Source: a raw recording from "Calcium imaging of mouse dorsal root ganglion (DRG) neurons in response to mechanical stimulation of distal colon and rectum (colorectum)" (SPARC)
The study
The authors keep DRGs (T12 to S1) connected to the colorectum ex vivo, stimulate the bowel mechanically (distension, mucosal shear) and then chemically, and image whole ganglia to find which colorectal sensory neurons respond and where they lie.

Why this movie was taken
It is one of many routine recordings across mice, ganglia and stimuli, not chosen for its content. It shows the S1 DRG of mouse 20200414 (female, 17.5 weeks, zymosan group). VGLUT2 sensory neurons express GCaMP6f (brighter when calcium rises); widefield. The stimulus, read from the file name, is fluid flow along the colorectal lining; onset times are not recorded. "Lyr2" probably means a second focal layer. Top: fluorescence as deposited, reduced in size. Bottom: same field, aligned, each spot's rise over baseline relative to its surroundings (black none, white 4%), lightly smoothed; it hides field-wide changes, and movement, focus shifts or debris can light it up. Rings or crescents there when tissue shifts are probably dust. 175 frames, about 35 s (estimated from this mouse's other recordings), one in 12 kept, so brief events can be missed. Scale unknown. Only a small share of neurons serve the colon.

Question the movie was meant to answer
Do any neurons in this ganglion change calcium during mucosal shear, and if so which and when?

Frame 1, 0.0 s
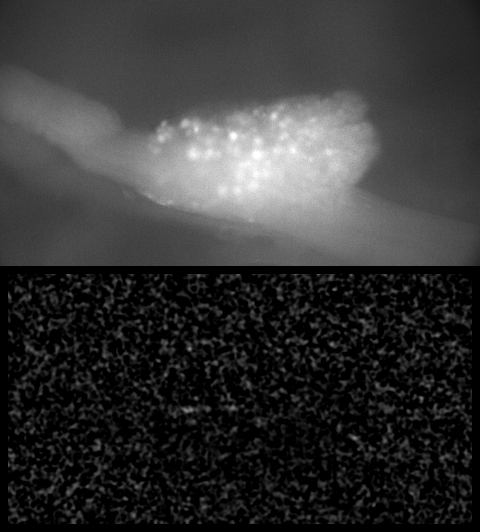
The S1 dorsal root ganglion houses the cell bodies of sensory neurons, whose single axon splits into one branch to peripheral targets and one into the spinal cord. The ganglion swells between two tapering nerve trunks, and round GCaMP6f-bright somata crowd its upper margin and centre; the hazier lower part probably holds axon bundles or cells out of focus. A few of these neurons should supply the colorectum, which sacral ganglia are known to serve through the pelvic nerve. In such afferents, fluid shear on the mucosa can open mechanically gated channels in the endings; spikes then travel toward the cord, and those that invade the soma open voltage-gated calcium channels, so GCaMP brightens quickly and fades over a second or more. The recording asks which somata do this; zymosan, used elsewhere to sensitise colonic afferents, may have made endings more excitable.

For now no neuron shows a convincing calcium rise. Bright somata show resting calcium, indicator level or focal depth, not necessarily firing. The map is mostly noise; its faint flat streaks lie along the edges of bright central somata rather than filling them, which suggests slight tissue movement. Whether flow has begun is unknown.

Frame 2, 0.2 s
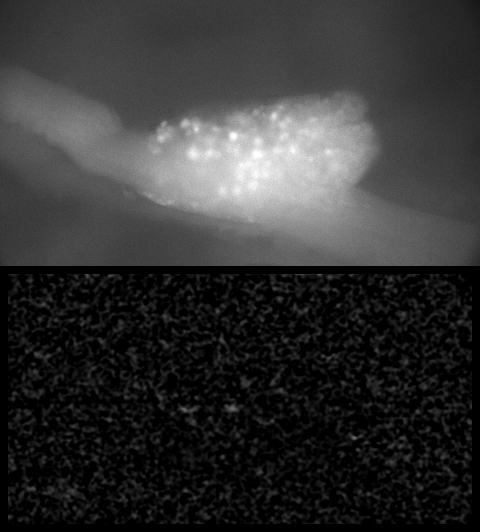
The ganglion stays at baseline over this fifth of a second: no soma shows a calcium rise that fills its outline, in either the bright upper group or the centre. The two faint streaks remain where they were, beside bright central neurons. One seems to lie along the top of its soma and the other along the bottom of a different one, so a small focus change or uneven tissue movement explains them better than firing or a simple sideways shift.

GCaMP6f can begin to brighten within tens of milliseconds of a burst, so 0.2 s could catch the start of a response, though weak firing, or spikes that fail to invade the soma, could go unseen. Either flow has not begun, or the imaged neurons do not supply the stimulated mucosa or are not driven by it. This frame cannot separate these.

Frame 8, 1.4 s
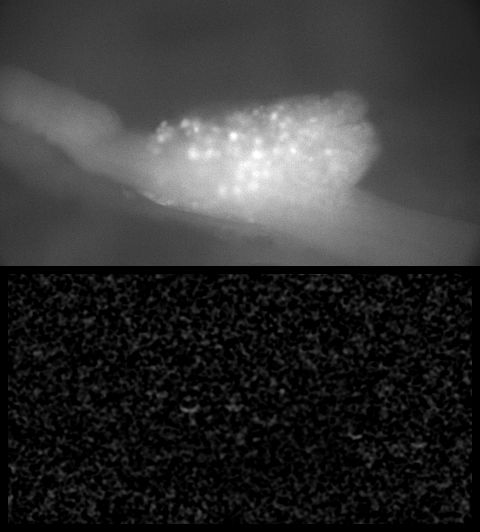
The neurons remain at rest through 1.4 s: no soma develops a calcium rise that fills its outline, and the bright upper and central cells keep their relative brightness. A strong burst early in this interval should still be visible, because somatic calcium and GCaMP6f usually take a second or so to recover. Weak firing, or spikes that do not invade the soma, could still be missed.

The central streak has sharpened into an upward-opening crescent that sits above a bright soma rather than inside it. Similar faint arcs lie at the ganglion's far lower margin and, by 1.4 s, apparently just beyond it, where no somata are seen. Matching arcs on and off the ganglion fit fixed dust against slightly drifting tissue better than the focus change or uneven movement I favoured earlier, at least for the crescent. A small drift could come from bath flow or pull from the attached bowel, so it does not show that shear has begun.

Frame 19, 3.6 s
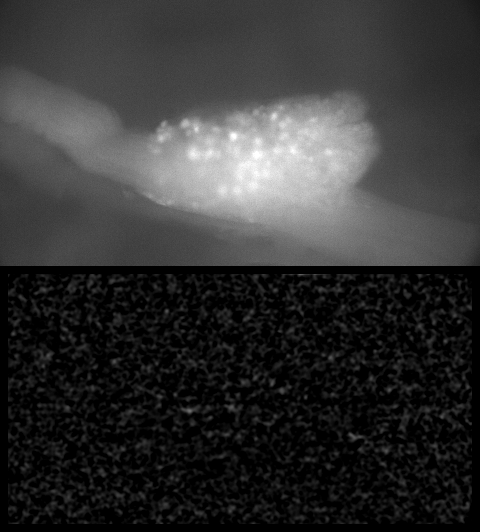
The S1 neurons still show no resolvable calcium response over these 2.2 s: no soma brightens across its whole outline, and the bright upper and central cells keep their relative brightness. The one candidate is a flat streak along the lower edge of a bright central soma, which is strongest around 2.2 to 2.8 s and about a third weaker by 3.6 s, though still plain. A spike burst would raise calcium through the cell body and clear over a second or so, whereas this signal stays at one edge and never clears. A second streak beside a neighbouring soma and the arc near the ganglion's far lower margin also hold their places, so fixed dust or a camera pattern against the tissue explains them better than firing.

More than two seconds without a response makes a brisk burst in these in-focus cells unlikely so far. It still does not show that they ignore shear: flow may not have started, the few colonic afferents may lie at another depth, or weak firing may raise somatic calcium too little to stand out from noise.

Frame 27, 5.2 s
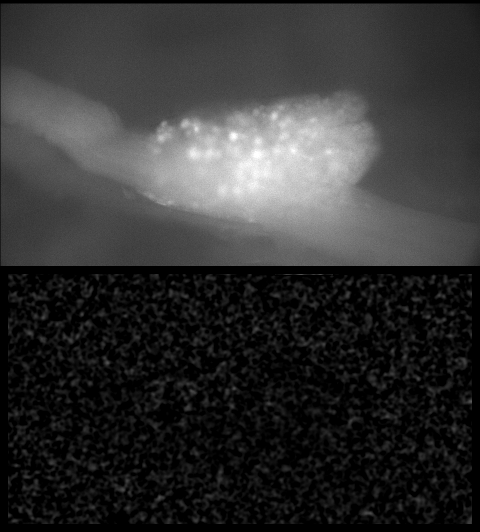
The ganglion is abruptly displaced at 5.2 s, by roughly a third of a soma's width, while its neurons stay at resting calcium. The movement is inferred: blank margins appear along two edges of the deposited image, which suggests that an alignment step moved the frame back. Until 5.0 s the streaks beside the two central somata, with smaller spots near the upper group, keep their places and are slightly stronger around 4.2 to 4.8 s. They then vanish together, none having filled a cell body. Activity in several afferents could in principle be synchronous, but calcium would not clear from them all at the moment the tissue moves. Their loss therefore fits dust and camera patterns that stay put while the ganglion shifts.

The movement may itself mark the stimulus. In a distension recording of this same ganglion, similar displacements come as four episodes of about 5 s and growing size, as expected if each pressure step, 5 s long in an earlier protocol (PMC6513768), pulls on the ganglion through the attached bowel and nerve. In a shear recording at another focal layer the ganglion jumps at 5.8 s. Flow has therefore probably just begun, though nothing here records it directly. No soma answers within this first instant.

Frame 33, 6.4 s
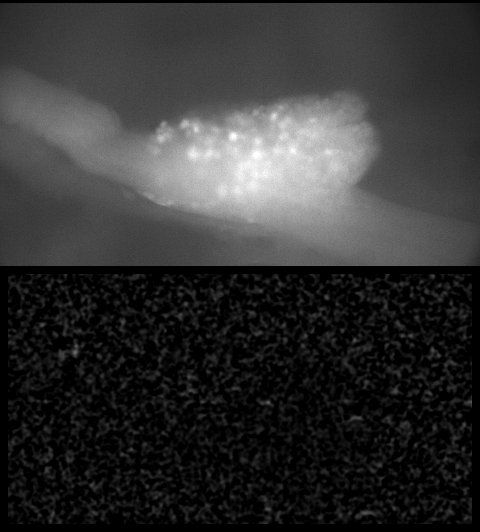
The S1 neurons remain at resting calcium through 6.4 s, with no soma brightening across its outline, although flow has probably begun. The ganglion stays displaced, and the streaks that appear by 5.4 s are in new places: above the upper and central somata rather than where they lay before, with the arc in the far part of the ganglion now an upper rim instead of a lower one and a new arc beyond the lower edge. Dust would show opposite rims in this way when the tissue shifts past it; firing neurons would keep their own outlines. That supports my reading that these signals follow image position rather than calcium.

One further signal appears around 6.0 s and sharpens by 6.4 s, but it lies along the upper edge of the nerve trunk, away from the visible somata. Axons there could carry afferent spikes, yet a spike crosses this distance in milliseconds and a single axon's calcium rise would probably be too faint for widefield imaging. A small shift of the trunk edge or passing debris is likelier.

In the first second after the jump, then, shear has recruited no visible neuron.

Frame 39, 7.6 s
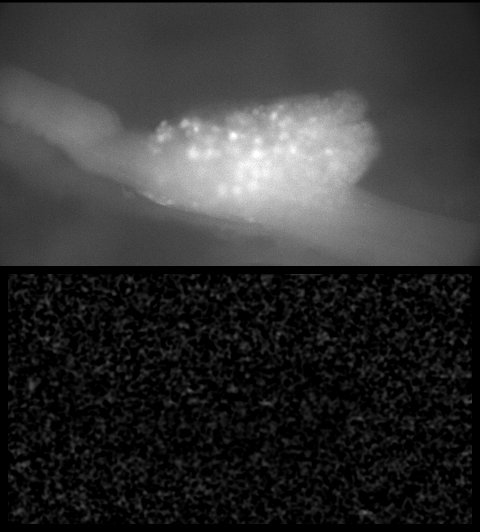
The S1 neurons stay at resting calcium through 7.6 s, with no cell body brightening across its outline. The signal on the upper edge of the nerve trunk fades by 6.8 s and is lost by about 7.2 s, without spreading along the trunk or being followed by a rise in any visible soma. That gives no support to a propagating axonal volley, although spikes too weak to see could still pass. A different faint patch appears near the trunk's lower border by 7.4 to 7.6 s. Brief signals at separate places on a trunk without visible somata fit drifting debris, small movements of its edges or noise better than calcium.

The ganglion stays displaced, and the streaks beside the central somata, the far arc and the arc beyond the ganglion hold their places, still without a somatic response. If the displacement does mark flow, over two seconds of shear have passed without a brisk burst in these cells, so the few colonic afferents may be silent, weakly driven or out of focus.

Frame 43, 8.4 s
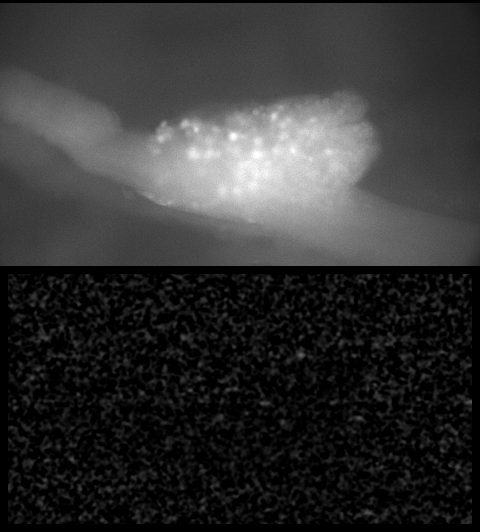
The S1 neurons stay close to resting calcium through 8.4 s, with no clear rise in the bright upper or central cell bodies. The faint patch near the lower border of the nerve trunk is gone by about 8.0 s without a somatic rise following it, so it still gives no support to an axonal volley.

A small, compact spot appears by 8.2 s and holds its place at 8.4 s. It is the most soma-like signal for several seconds, but it lies one or two cell widths outside the ganglion's upper edge, where there is no neuron. Debris in the bath or noise is therefore a better explanation than an active cell, and it shows how strong a chance signal can look in this map. A fainter patch next to a central soma in these two frames barely exceeds the noise. The ganglion remains displaced, so if the bowel is being perfused, shear has not yet driven a visible neuron.

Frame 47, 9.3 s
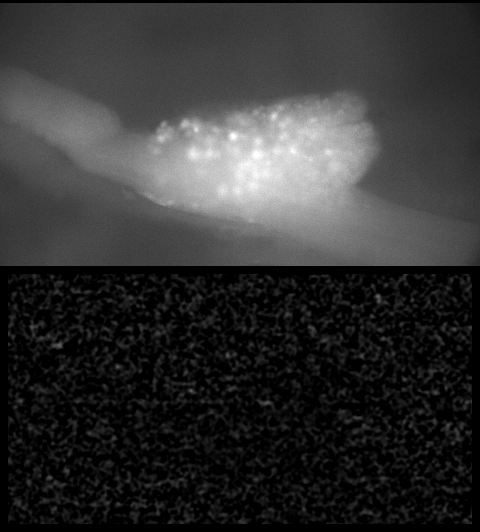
The S1 neurons remain near resting calcium through 9.3 s, with no bright upper or central soma filling with signal. The compact spot above the ganglion is already faint at 8.6 s and lost in noise by 8.9 s, and no neuron beneath or beside it follows, as expected of debris or noise outside the tissue.

By 9.3 s a small signal lies at or just above the upper edge of the nerve trunk, near where an earlier one came and went, and a similar spot appears well off the ganglion, where there are no visible neurons. Neither therefore suggests an afferent volley. A faint point beside the upper group at 9.1 and 9.3 s lies among flat streaks and barely exceeds noise.

The ganglion is still displaced, now for about four seconds. If that marks flow, shear has not recruited a visible neuron, and any quick burst at its onset would already have risen and begun to fade.

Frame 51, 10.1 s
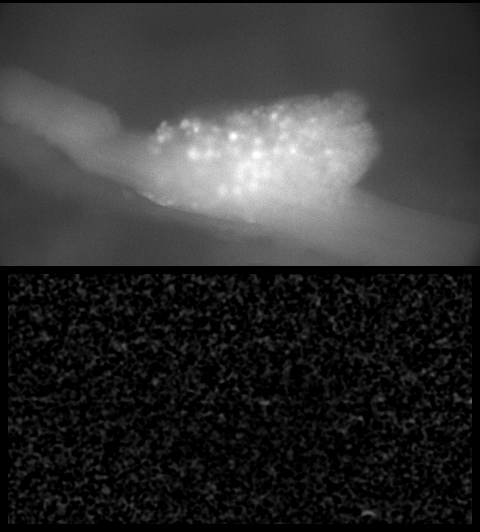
The S1 neurons stay near resting calcium through 10.1 s, with no soma filling with signal. The streaks beside the central somata flicker around the same level they have held since the ganglion was displaced, no more than spots off the tissue do, and they do not strengthen together. There is thus no sign that shear has recruited several afferents at once. The signal at the nerve trunk's upper edge weakens by about 9.7 s with no somatic rise after it.

The arc beyond the ganglion is clearest around 9.7 to 9.9 s. It probably overlies the other nerve trunk rather than empty background, but its narrow curved shape, constant in one place since the displacement, suits dust better than axonal calcium.

A faint point at or just outside the border of the upper somata, at 9.9 and 10.1 s, barely exceeds noise. A dim, weakly active neuron is possible, but would need to persist and fill a cell body.

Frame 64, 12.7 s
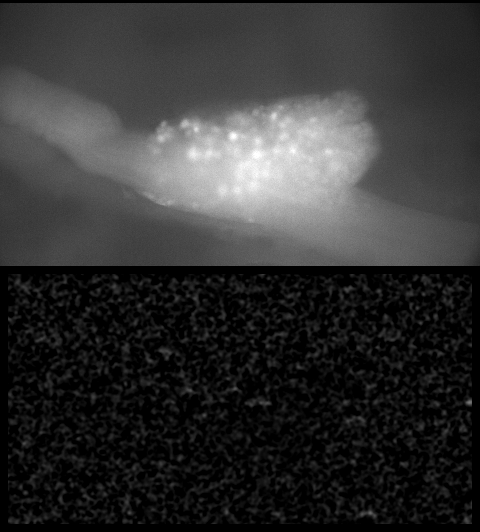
The S1 neurons stay near resting calcium from 10.1 to 12.7 s, with no bright upper or central soma filling with signal. The most obvious signal is in the far, hazier part of the ganglion, a little stronger around 10.5 s than at 12.7 s. A slow fade like that could be calcium clearing from a neuron below focus, blurred by scattering. However, the change is no larger than the noise, no discrete soma is visible there, and it sits on the arc that has marked this place since the ganglion was displaced, so dust against shifted tissue is likelier.

The nerve trunk's upper edge carries another faint patch at 11.9 to 12.3 s, which weakens without a somatic rise after it. By 12.7 s, faint signals border some upper and central somata, while another lies just outside the ganglion; all fall among the standing streaks or within noise.

The ganglion remains displaced, so flow is probably continuing. Sustained shear, which in principle could keep a slowly adapting afferent firing, has raised no visible soma's calcium steadily.

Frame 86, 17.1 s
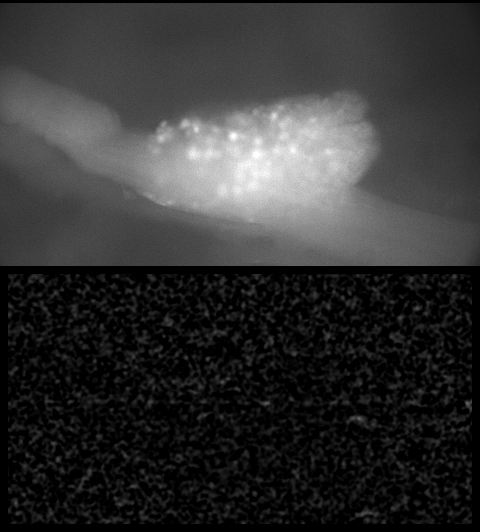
The S1 neurons stay near resting calcium from 12.7 to 17.1 s, with none of the bright upper or central cell bodies filling with signal. The patch in the far part of the ganglion stays present, apart from brief dips into the noise near 13 s, and is slightly clearer by 17.1 s. Spike-driven calcium in a buried neuron would rise and fall with its firing; this signal has stayed about level since the ganglion was displaced, and it is a narrow arc over no distinct soma, resembling the one over the other nerve trunk. Dust against the shifted tissue remains likelier.

The upper edge of the first trunk shows faint signals again from about 14.1 to 15.7 s, with no somatic rise after them. A brief streak beside an upper-central soma at 16.3 s also fails to last.

Nearly half the recording has passed without a resolvable response. If the displaced ganglion means that flow is running, about twelve seconds of shear have not driven these in-focus neurons strongly enough to show.

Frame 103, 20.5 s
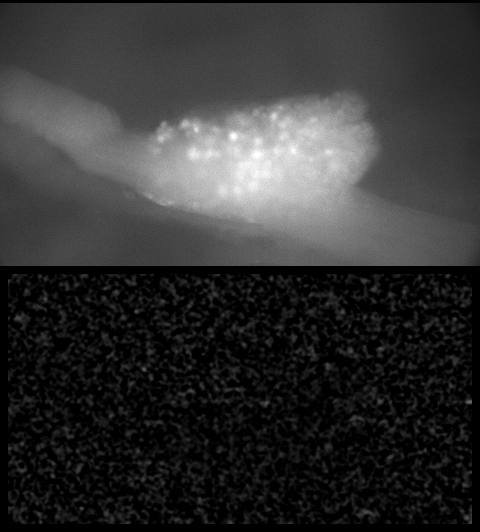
The S1 neurons stay near resting calcium from 17.1 to 20.5 s, with no bright upper or central soma filling with signal. A faint spot appears among the upper somata at 18.9 s, is lost at 19.3 s, and weak streaks lie nearby at 19.9 and 20.5 s. Repeated weak firing by one neuron could flicker like this, but the signal changes shape, barely exceeds noise, outlines no cell body and lies on one of the streaks present since the ganglion was displaced.

The arc in the far part of the ganglion and the one over the other nerve trunk vary slightly but keep their places and average strength. A buried neuron's calcium would rise and fall with its firing, so two such steady rims favour dust and weaken the case for activity there.

The ganglion has now been displaced for about fifteen seconds. Shear, if that is what holds it, has still not recruited a visible neuron.

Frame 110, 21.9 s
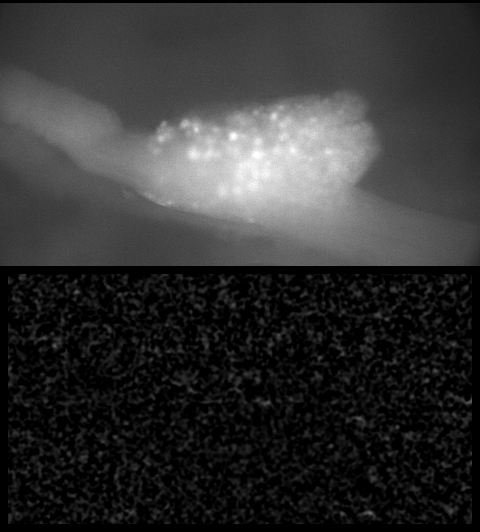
The S1 neurons stay near resting calcium from 20.5 to 21.9 s, with no bright upper or central soma filling with signal. The arc in the far part of the ganglion briefly rounds into a faint, nearly closed ring around 20.9 s, then opens again. A buried neuron could look round, but spike-driven calcium would brighten its interior and then decay. Here the centre stays dark and the rim keeps about the same strength, so dust against the displaced tissue remains likelier, with noise closing the ring.

The streak beside a central soma remains clear, and at 21.5 s it lies on a line that continues beyond the ganglion, which again points to a camera-row effect.

A small spot near the ganglion's upper margin at 20.5 to 20.7 s is lost by 20.9 s, too quickly for a convincing somatic transient. No afferent is evidently recruited, although the displaced ganglion suggests that flow is still running.

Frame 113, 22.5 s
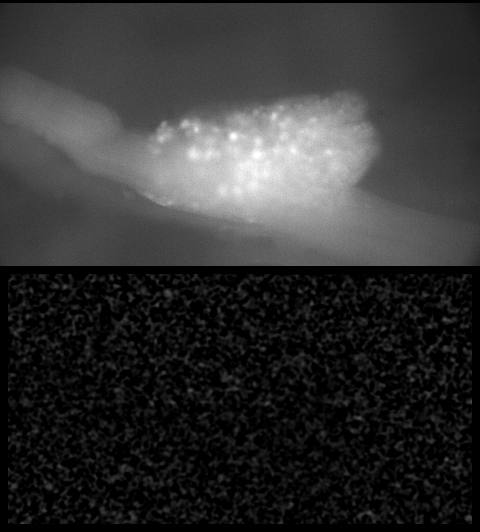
The S1 neurons stay near resting calcium from 21.9 to 22.5 s, with no upper or central soma filling with signal. The streak beside a central soma and the arcs in the far part of the ganglion and over the other nerve trunk are a little fainter at 22.5 s than at 22.1 s, but they have dipped like this before, and the change is within the noise. The ganglion has not moved back: the blank image margin is unchanged, so the conditions that produce the streaks still hold.

With the streaks at a low point, the map shows no soma signal among them. That is useful evidence against a strong response hidden near the central cells, although a weak or out-of-focus afferent could still be missed. If flow is running, it has now lasted about seventeen seconds, and neither a burst at its start nor a slow build-up of calcium has appeared in a visible soma.

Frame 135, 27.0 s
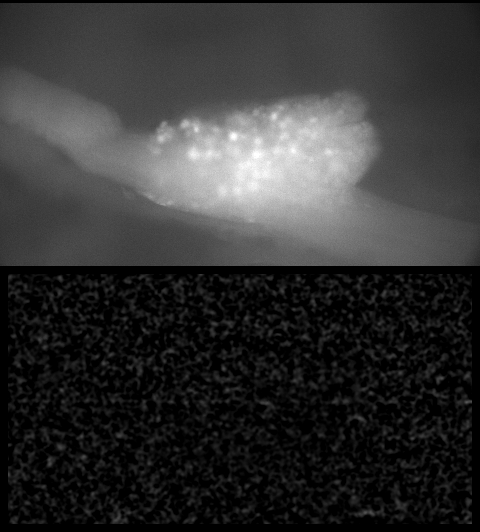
The S1 neurons stay near resting calcium from 22.5 to 27.0 s, with no upper or central soma filling with signal. The region around the first nerve trunk and upper somata shows only frame-to-frame flicker, so there is no sign of an afferent volley or of delayed recruitment.

The arc in the far part of the ganglion stays at about the same strength throughout, changing outline from frame to frame, and always as a rim over no distinct soma. The arc over the other nerve trunk does the same, brightest around 26.1 s, and the two vary independently. Their fixed places, dark centres and steady strength favour dust against displaced tissue over a buried neuron or active axons.

The ganglion has stayed displaced for nearly 22 s. If that reflects flow along the bowel, any shear-sensitive colonic afferents in this layer are firing too weakly, or lie too deep, to show.

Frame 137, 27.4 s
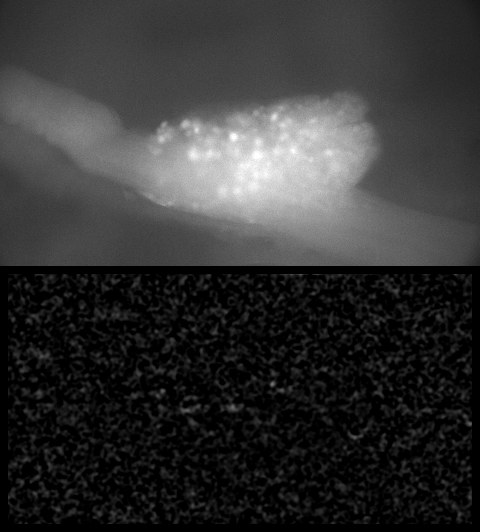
The ganglion springs back at 27.4 s to the position it held before 5.2 s, ending about 22 s of displacement, while the S1 neurons show no convincing calcium rise. The blank strip disappears, the far arc switches from its upper rim to its lower rim, and streaks return beside upper and central somata exactly where they lay in the first five seconds. Such a return fits tissue moving back across fixed dust; calcium would not flip an arc. A shear recording of this ganglion at another focal layer shows the same release at 27.8 s after a similar displacement, so flow along the bowel has probably just stopped.

An afferent firing as flow ends is possible, and GCaMP6f can brighten within 0.2 s. The compact spot on a bright soma near the upper margin might suggest this, but a similar spot sat on the same cell before the displacement began. It therefore belongs to this tissue position, in which the somata are also slightly sharper, and gives no evidence of recruitment by shear.

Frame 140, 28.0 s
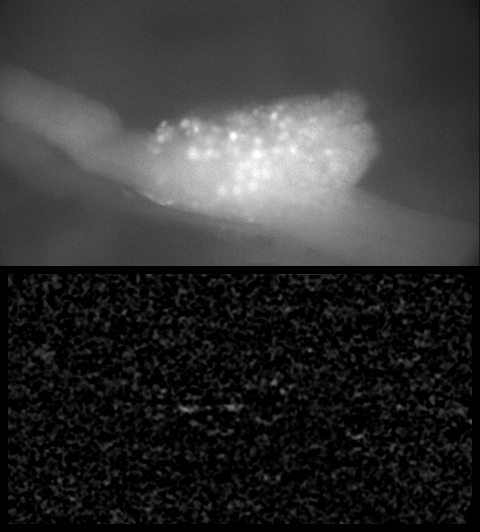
The S1 neurons show no new calcium rise from 27.4 to 28.0 s, with the ganglion back in its original position. The spot on the upper-margin soma holds its place, joined by a second over what looks like a neighbouring bright cell and a third in the cluster beside the first nerve trunk. Afferents firing weakly and continuously could keep somatic calcium slightly raised like this. However, all three places carried similar spots in the first five seconds and lost them while the ganglion was displaced, which points to tissue position rather than spikes. None grows, decays or clearly fills its cell.

Upward-opening arcs in the far part of the ganglion and below a central soma are clear at the same time, and the central streaks lie on a line that reappears beyond the ganglion. The somata became slightly crisper as the tissue returned, so a small focus change could also brighten the centres of bright cells without any firing. If flow stopped at 27.4 s, no visible neuron marks its end with a burst.

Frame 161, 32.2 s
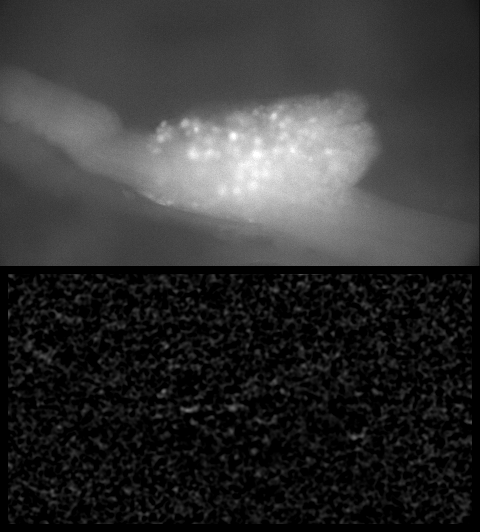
The S1 neurons stay near resting calcium through 32.2 s. The spot in the bright cluster beside the first nerve trunk and the pair on the upper-margin somata all persist, flickering around steady levels; the cluster spot is clearest around 31.4 to 31.8 s and the pair is a little fainter by 32.2 s. Slow, weak firing in a colonic afferent could hold calcium up for several seconds, but these signals returned in the same instant that the ganglion moved back, at places already lit before it was displaced, and they show neither a peak nor a decay. Position and focus of these sharp-edged cells explain them better than spikes.

The central streaks, their neighbouring crescent and the arc in the far part of the ganglion also remain, as expected while the tissue keeps its place. The patch on the first trunk keeps to one area without spreading, so it suggests no volley.

If flow ended at 27.4 s, these seconds are recovery, and no neuron shows a delayed discharge.

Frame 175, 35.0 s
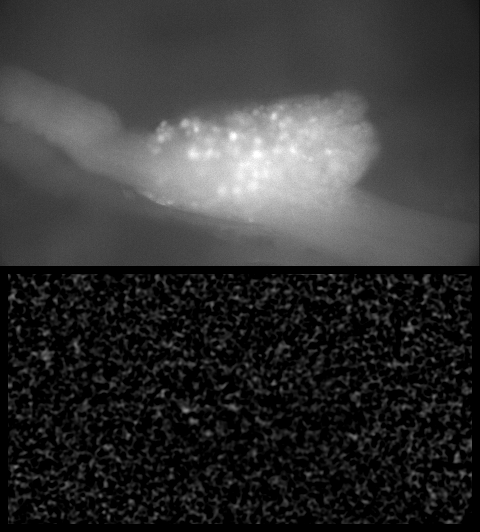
The S1 neurons end the recording near resting calcium, with no upper or central soma filling with signal between 32.2 and 35.0 s. The spots on the cluster beside the first nerve trunk and on the upper-margin somata, the central streaks and the far arc all hold their places until about 34.6 s. A single burst's calcium would have cleared long before, so tissue position remains the better explanation. Stronger grain at 35.0 s, on and off tissue, makes the last frame hard to read.

Across about 35 s, then, no neuron shows a convincing response to mucosal shear, either while the ganglion was displaced, when flow was probably running, or after its release. A transient of about 2% of soma brightness that decayed over a second would nearly always have stood out, and one of 1% usually not. A negative S1 layer is unsurprising: an earlier study found 8.3% of 791 colorectal afferents in S1, only 19.7% of them mucosal (PMC6513768), or about 13 cells in 14 mice. The layer may hold none, their firing may be too weak, or flow may not have driven the endings. The movie cannot choose between these, nor show whether zymosan altered sensitivity.

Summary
The S1 ganglion holds the cell bodies of sensory neurons, a few of which probably supply the colorectum. In such afferents, shear can open mechanically gated channels in mucosal endings. Spikes that invade the soma then admit calcium and brighten GCaMP6f.

Over about 35 s the visible neurons stayed near resting calcium, and none showed a rise that filled its outline and then decayed. The clear event was mechanical: the ganglion was displaced at 5.2 s, by roughly a third of a soma's width, and sprang back at 27.4 s. The same ganglion moves from 5.8 to 27.8 s in another layer's shear recording, and in four episodes of about 5 s and growing size during distension. Bowel stimulation therefore probably pulls on the ganglion, and flow probably ran from about 5 to 27 s.

Other signals were streaks, arcs and spots in two sets, one before and after the displacement and one during it. Spots on two upper-margin somata and one beside the first nerve trunk, the most cell-like of these, belong to the first set. They follow tissue position, dust and slight sharpness changes rather than firing.

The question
No neuron in this layer changed calcium convincingly, so I can name neither a responder nor a time. A transient of about 2% decaying over a second would nearly always have stood out; one of 1% usually would not. The same measurement finds an 8% transient in one soma of this ganglion in the other shear recording.

This argues against strong responses in the in-focus cells during the probable flow period. It does not show that the ganglion lacks shear-sensitive neurons: flow times are inferred, brief events may fall between kept frames, and deep or weakly firing afferents could be missed. Few are expected: an earlier study found 8.3% of 791 colorectal afferents in S1, 19.7% of them mucosal and none muscular-mucosal (PMC6513768), about 13 cells in 14 mice.

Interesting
1. Displacement of the ganglion may time the stimulus in recordings without onset marks. I am fairly confident, because the distension recording moves in four growing episodes. Recording bowel pressure or flow with the images, and repeating with the nerve slackened, would test it.

2. In the other shear recording, a soma near the upper margin jumps by about 8% at 2.8 s and recovers over one to two seconds, three seconds before that ganglion moves. It may be spontaneous firing; here the same place stays quiet. One event cannot link it to zymosan. Long unstimulated recordings in zymosan and control mice would test that.

3. Resting brightness differs greatly between somata and stays stable. This could reflect indicator level, resting calcium or depth. The difference is certain, its cause unknown. Ionomycin calibration, a calcium-insensitive reference marker and optical sectioning would separate these.

